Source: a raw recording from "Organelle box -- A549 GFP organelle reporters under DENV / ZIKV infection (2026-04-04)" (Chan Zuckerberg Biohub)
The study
Live A549 human lung adenocarcinoma cells, each well carrying one GFP-tagged organelle marker, were imaged in 3D every 6 h on a spinning-disk confocal, either uninfected or infected with Dengue or Zika virus. The collection covers seven markers, with one well per condition for this one.

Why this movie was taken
It is one of several fields from the Zika well (A3) of the LAMP1 line; companion fields come from uninfected (A1) and Dengue (A2) wells. It was not chosen for what it shows and may be uneventful. Left panel: GFP-tagged LAMP1, a marker for lysosomes, as a maximum projection that may not span the cells' whole depth, shown with gamma 0.7 and fixed contrast; the brightest parts can saturate. Right panel: label-free phase of the same field, one plane. Scale 0.352 µm per pixel. Only 5 frames, at 0, 6, 12, 18 and 24 h after the first; filming began a few hours after virus was added, dose not given. No channel reports which cells are infected. Cells can move, divide or detach unseen between frames. Bleaching, drift and focus are uncorrected, and fields of one well may overlap.

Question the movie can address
Do the amount, brightness or distribution of the LAMP1 signal, or the shape and number of the cells, change over 24 h in the Zika well, or do they stay the same?

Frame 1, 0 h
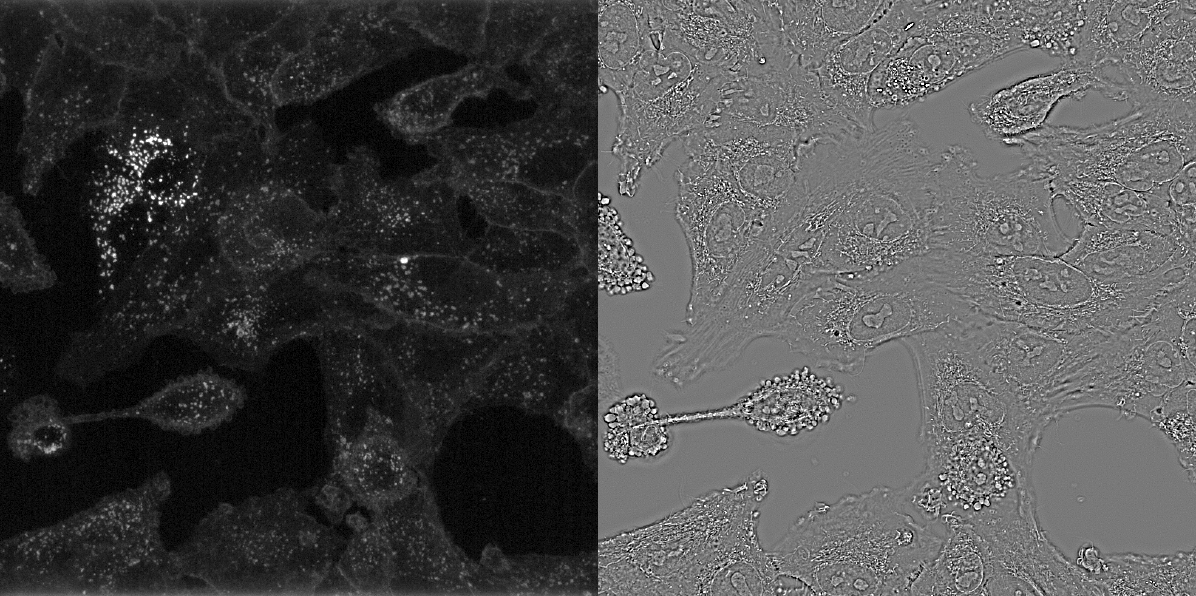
These A549 cells, derived from a human lung tumour, digest endocytosed and autophagic cargo in lysosomes, acidic compartments whose membrane is lined by the glycoprotein LAMP1. New LAMP1 reaches them from the Golgi, in HeLa cells mostly by way of the plasma membrane (PMC13193097), and motors carry lysosomes along microtubules between the cell centre and the edge. From other work, Zika enters by endocytosis, fuses in acidifying endosomes and replicates on remodelled ER, so lysosomes could respond through altered trafficking, autophagy or stress. The movie asks whether they do.

At this first time point, hours after virus was added, most cells are flat and spread in an incomplete sheet that leaves about a fifth of the field bare, with intact nuclei and nucleoli in phase. Their LAMP1 sits in scattered puncta, clustered beside the nucleus in some cells, and faintly outlines cell borders, consistent with a surface pool. Far brighter puncta crowd around and between two neighbouring nuclei, so they belong to two adjacent cells or one binucleate cell. Higher tag expression or lysosome accumulation could explain them.

A few cells are already compact and knobbly. Two are joined by a thin strand, either a late division bridge or a retraction tether, and one of them carries LAMP1 around a dark, rounded space, perhaps a vacuole or the nucleus. Similar knobbly cells lie in uninfected companion fields at this time, so infection is not needed to explain the shape; nothing here identifies infected cells.

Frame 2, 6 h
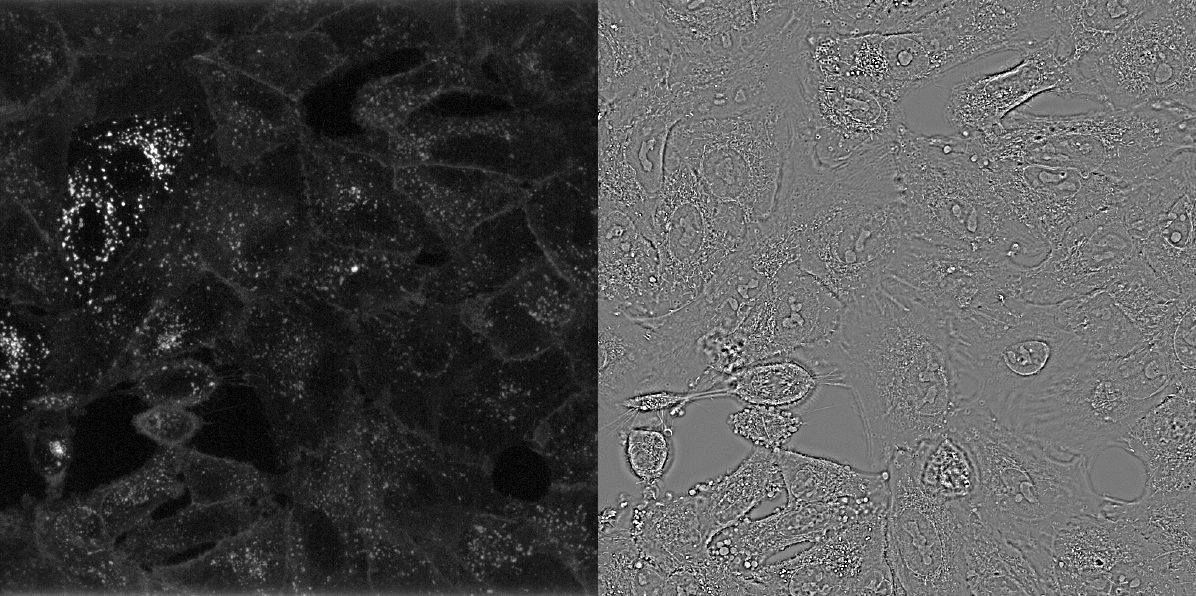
The cells are closing the gaps in their sheet, and most keep their lysosomes much as before. Bare area has fallen from about 19% to 4% of the field: the large opening on one side has mostly filled and the round hole has shrunk to a fraction of its size, probably through spreading and migration; division may add cells, but none is caught here. Most cells still hold dim, scattered LAMP1 puncta with faint borders, and the punctate signal per cell-covered area is almost unchanged, so no field-wide lysosomal accumulation, clustering or loss appears.

The brightest puncta now ring one nucleus and crowd beside its neighbour. The cytoplasm and surface around them are darker in LAMP1 than in adjoining cells, so these cells hold their reporter in lysosomes and little of it elsewhere. That is not what high expression alone predicts; efficient delivery to lysosomes, slow turnover or lysosome accumulation would fit better. Another bright cell lies at the edge; it may have crawled in.

The strand-joined pair no longer looks the same. Several compact cells now occupy that gap: a spindle-shaped one is tied by thin fibres to an oval one, perhaps the former pair, and another holds tightly gathered LAMP1, but six hours is too long to match identities. Their shape could reflect motility, division or stress, and infection remains untested.

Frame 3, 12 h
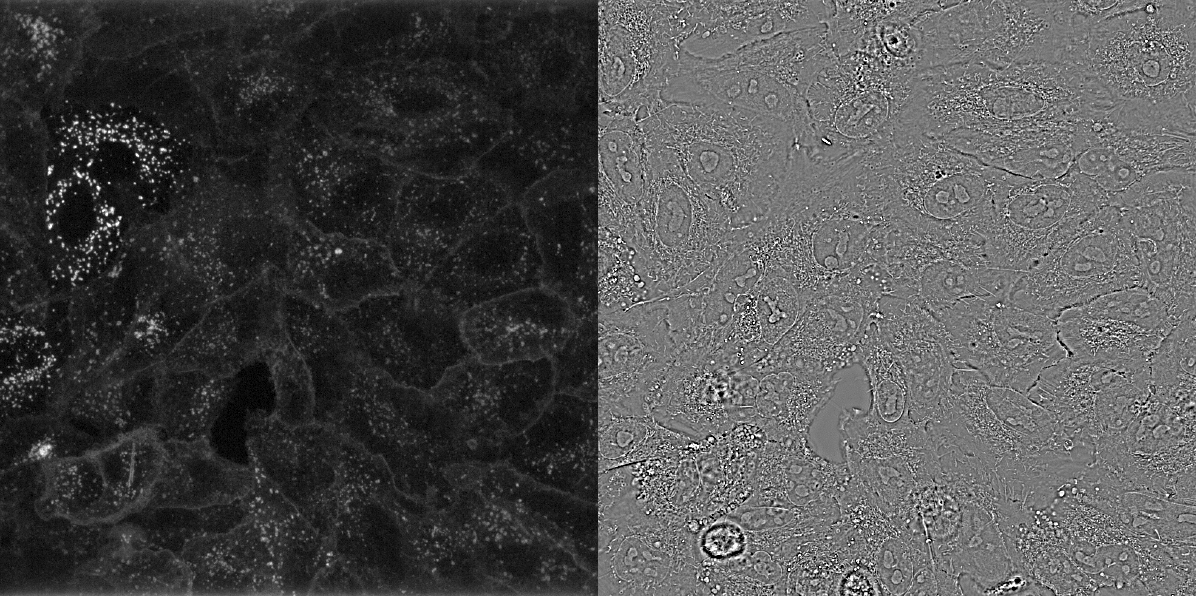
The cells have nearly sealed their sheet, which argues against widespread cell loss so far. The round hole and upper openings have closed, and only a curved crevice, under 1% of the field, remains of the large gap. Most of the compact cells there are no longer recognisable; probably they flattened and joined the sheet, though some could have detached. One probably kept its signature: a tight, bright LAMP1 clump still sits almost where a compact cell held one at 6 h, now beside the nucleus of a flatter cell. A few sharply rounded, refractile cells sit on or in the layer and could be dividing or dying.

Next to that clump, one cell or close pair has a thick LAMP1 outline and contains a straight LAMP1 line about 16 µm long. The line lies inside the outline, to one side of a fainter curved border between two dark spaces, so it need not be where two cells meet; a membrane fold, a stiff LAMP1-coated body or overlapping cells could make it. In phase this cell is already packed with coarse, refractile bodies.

The brightest lysosomes now surround two adjacent nuclei, having spread from a one-sided cluster around the second. The bright edge cell likewise shows puncta around a dark nuclear space instead of a tight clump. This suggests ordinary transport and flattening more than new accumulation. Elsewhere puncta stay dim and scattered, with a few clusters beside nuclei, so no field-wide LAMP1 response is evident.

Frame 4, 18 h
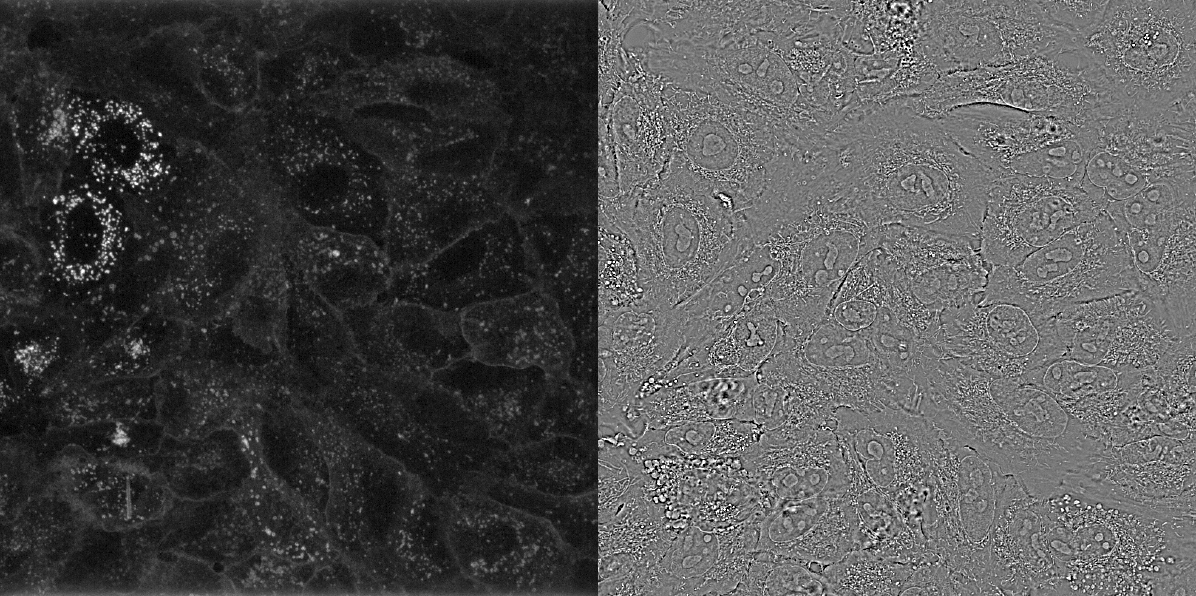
The cells have now sealed their sheet: the last crevice is filled, so spreading and migration still outweigh any cell loss. The most sharply rounded cells that sat on the layer are no longer recognisable; they may have flattened, perhaps after dividing, or detached between frames. Other refractile material stays at the upper edge of the field and near the old gap, so some rounded or dying cells, or their remains, probably persist on the sheet.

Lysosomes keep being repositioned without a field-wide gain or loss of LAMP1. The brightest puncta form two separate rings around two nuclei that have moved from about 25 to 35 µm apart, which favours two neighbouring cells over one binucleate cell. A dimmer cluster of larger LAMP1 bodies, from another cell, now touches one ring. At the edge, the bright puncta that surrounded a dark space are again a tight clump, probably the same cell drawing its lysosomes inward along microtubules, so that spread looks reversible. The tight clump by the old gap has stayed compact.

The outlined cell near the old gap still has its straight LAMP1 line, of similar length, so the structure lasts longer than a brief stage of division. In phase the coarse, refractile bodies now crowd its margin, but LAMP1 does not brighten to match. These could be lipid droplets, vacuoles or blebs; similar knobbly cells occur in uninfected fields, so they need not reflect infection.

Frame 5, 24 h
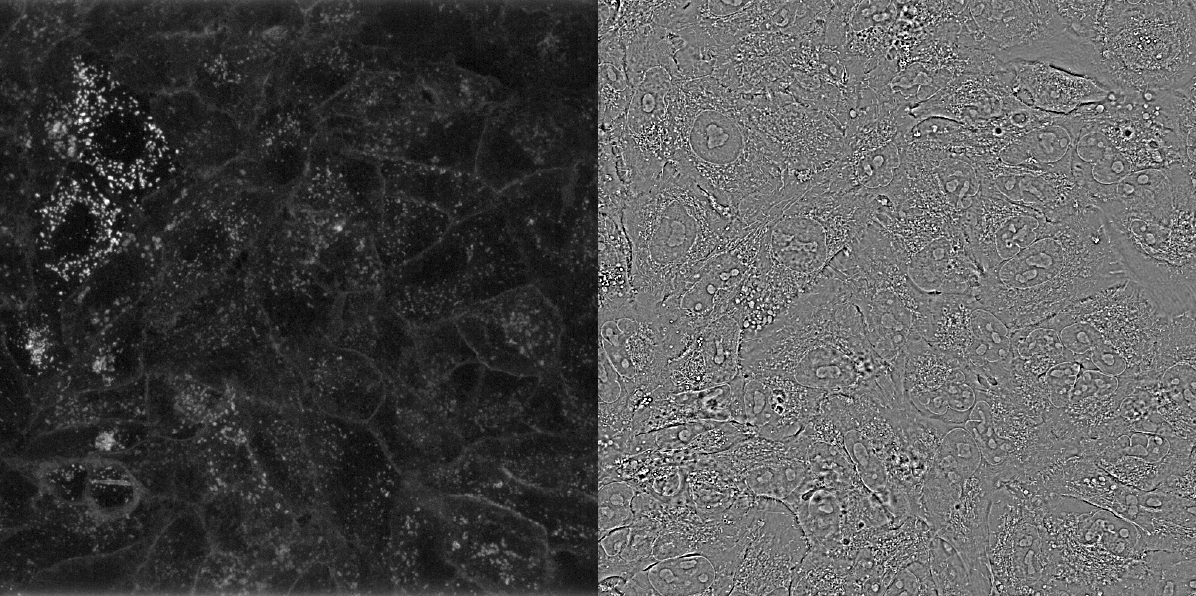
The cells are now packed into a tight, partly overlapping sheet: about 55 nuclei can be counted where there were about 33 at the start, more than the filled gaps alone would explain, so cells divided or crawled in unseen. LAMP1 traces more borders, especially away from the two bright cells, and its diffuse level is about 9% higher than at 18 h, probably because surface LAMP1 adds up where neighbouring membranes stand upright or overlap. A similar late rise in two of three uninfected fields makes a Zika cause less likely.

Lysosomes follow the changing shapes of their cells. In the bright pair, one perinuclear ring extends into an arm and the other becomes angular, without obvious gain or loss of puncta. A dimmer neighbour holds larger LAMP1 bodies, possibly swollen or clustered lysosomes, though similar ones were present at 18 h.

The outlined cell near the old gap, if it is the same one, is smaller and brighter-rimmed. Its two dark rounded spaces coincide with nuclei in phase, so they are probably two small cells or one binucleate cell and not vacuoles. The LAMP1 bar keeps its length but has turned by about 90° and crosses one nucleus, which suits a stiff, elongated body or fold that turned with its cell better than a border.

Over 24 h, the sheet filled without widespread death, and punctate LAMP1 per cell-covered area stayed within about 5% of its starting value. In three uninfected fields the same measure fell by a third to nearly a half. That difference cannot be assigned to Zika from one well per condition, and infection was not identified.

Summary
These A549 cells digest endocytosed and autophagic cargo in lysosomes, whose membranes carry LAMP1 and which motors move along microtubules. Over 24 h the cells closed an open sheet while their lysosomes kept rearranging without a field-wide change.

At 0 h flat cells bordered gaps covering about 19% of the field, and a few compact, knobbly cells lay in or beside them. By 6 h only 4% was bare. At 12 h one crevice remained and a few sharply rounded, refractile cells had appeared. By 18 h the sheet was sealed, and by 24 h it was more crowded, with more LAMP1-marked borders. Spreading and migration probably closed it; nuclei rose from about 33 to 55, so division or entry added cells, though no division was caught.

Most cells kept dim, scattered puncta throughout. The brightest puncta surrounded two neighbouring nuclei from the start, formed separate rings by 18 h and shifted shape by 24 h. A bright edge cell probably spread its lysosomes by 12 h and regathered them by 18 h; another cell kept a tight clump from 6 to 24 h.

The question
The movie answers the descriptive question well. Punctate LAMP1 per cell-covered area stayed within about 5% at all five times, and fell about 11% away from the bright cells; diffuse LAMP1 ended about 14% higher, with clearer borders at 24 h. Distribution changed in individual cells (6, 12 and 18 h). Cell shape, coverage and number changed clearly: gaps closed between 0 and 18 h, compact cells became scarcer and nuclei increased.

Companion fields give this steadiness some meaning. Two other Zika-well fields lost 0 and 9% of their punctate signal, while three uninfected fields lost 33 to 45%, even though all were filling their gaps. Zika-well cells may therefore retain more lysosomal LAMP1. But each condition is one well, the Zika well was already brighter at 0 h, and focus, bleaching or crowding could produce the same gap, so the difference cannot be credited to virus. The intact sheet does not exclude infection either: with a known dose of about one infectious particle per cell, A549 impedance began to fall only about 24 h after Zika was added, and cells detached by about 60 h (PMC9431523).

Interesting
1. Two neighbouring cells kept much brighter lysosomes for 24 h, while their cytoplasm and surface were darker in LAMP1 than their neighbours'. Their reporter is thus concentrated in lysosomes, which high expression alone would not predict; efficient delivery, slow turnover or lysosome accumulation might. In another field of this well, one such bright cluster became two separate ones between 0 and 6 h, as if daughters inherited the state. I am confident of the pattern, unsure of the cause. Lineage tracking, with antibody against total and surface LAMP1 and an acidity dye, would separate these.

2. A strongly outlined cell near the old gap held a straight LAMP1 bar about 16 µm long at 12 and 18 h; at 24 h a probable match held a bar of similar length turned by about 90° across a nucleus. A stiff LAMP1-coated body or a membrane fold fits better than a cell border, and the dark spaces beside it are probably nuclei. I am fairly sure of the bar, unsure of its nature. Filming every few minutes in 3D with a membrane dye would help.

3. The edge cell's lysosomes apparently spread and regathered, while another cell's clump persisted for 18 h, so perinuclear clumping may be reversible in some cells and lasting in others. Confidence is moderate, since identity is inferred. Faster imaging with microtubule or dynein perturbation, then viral staining, could test this.

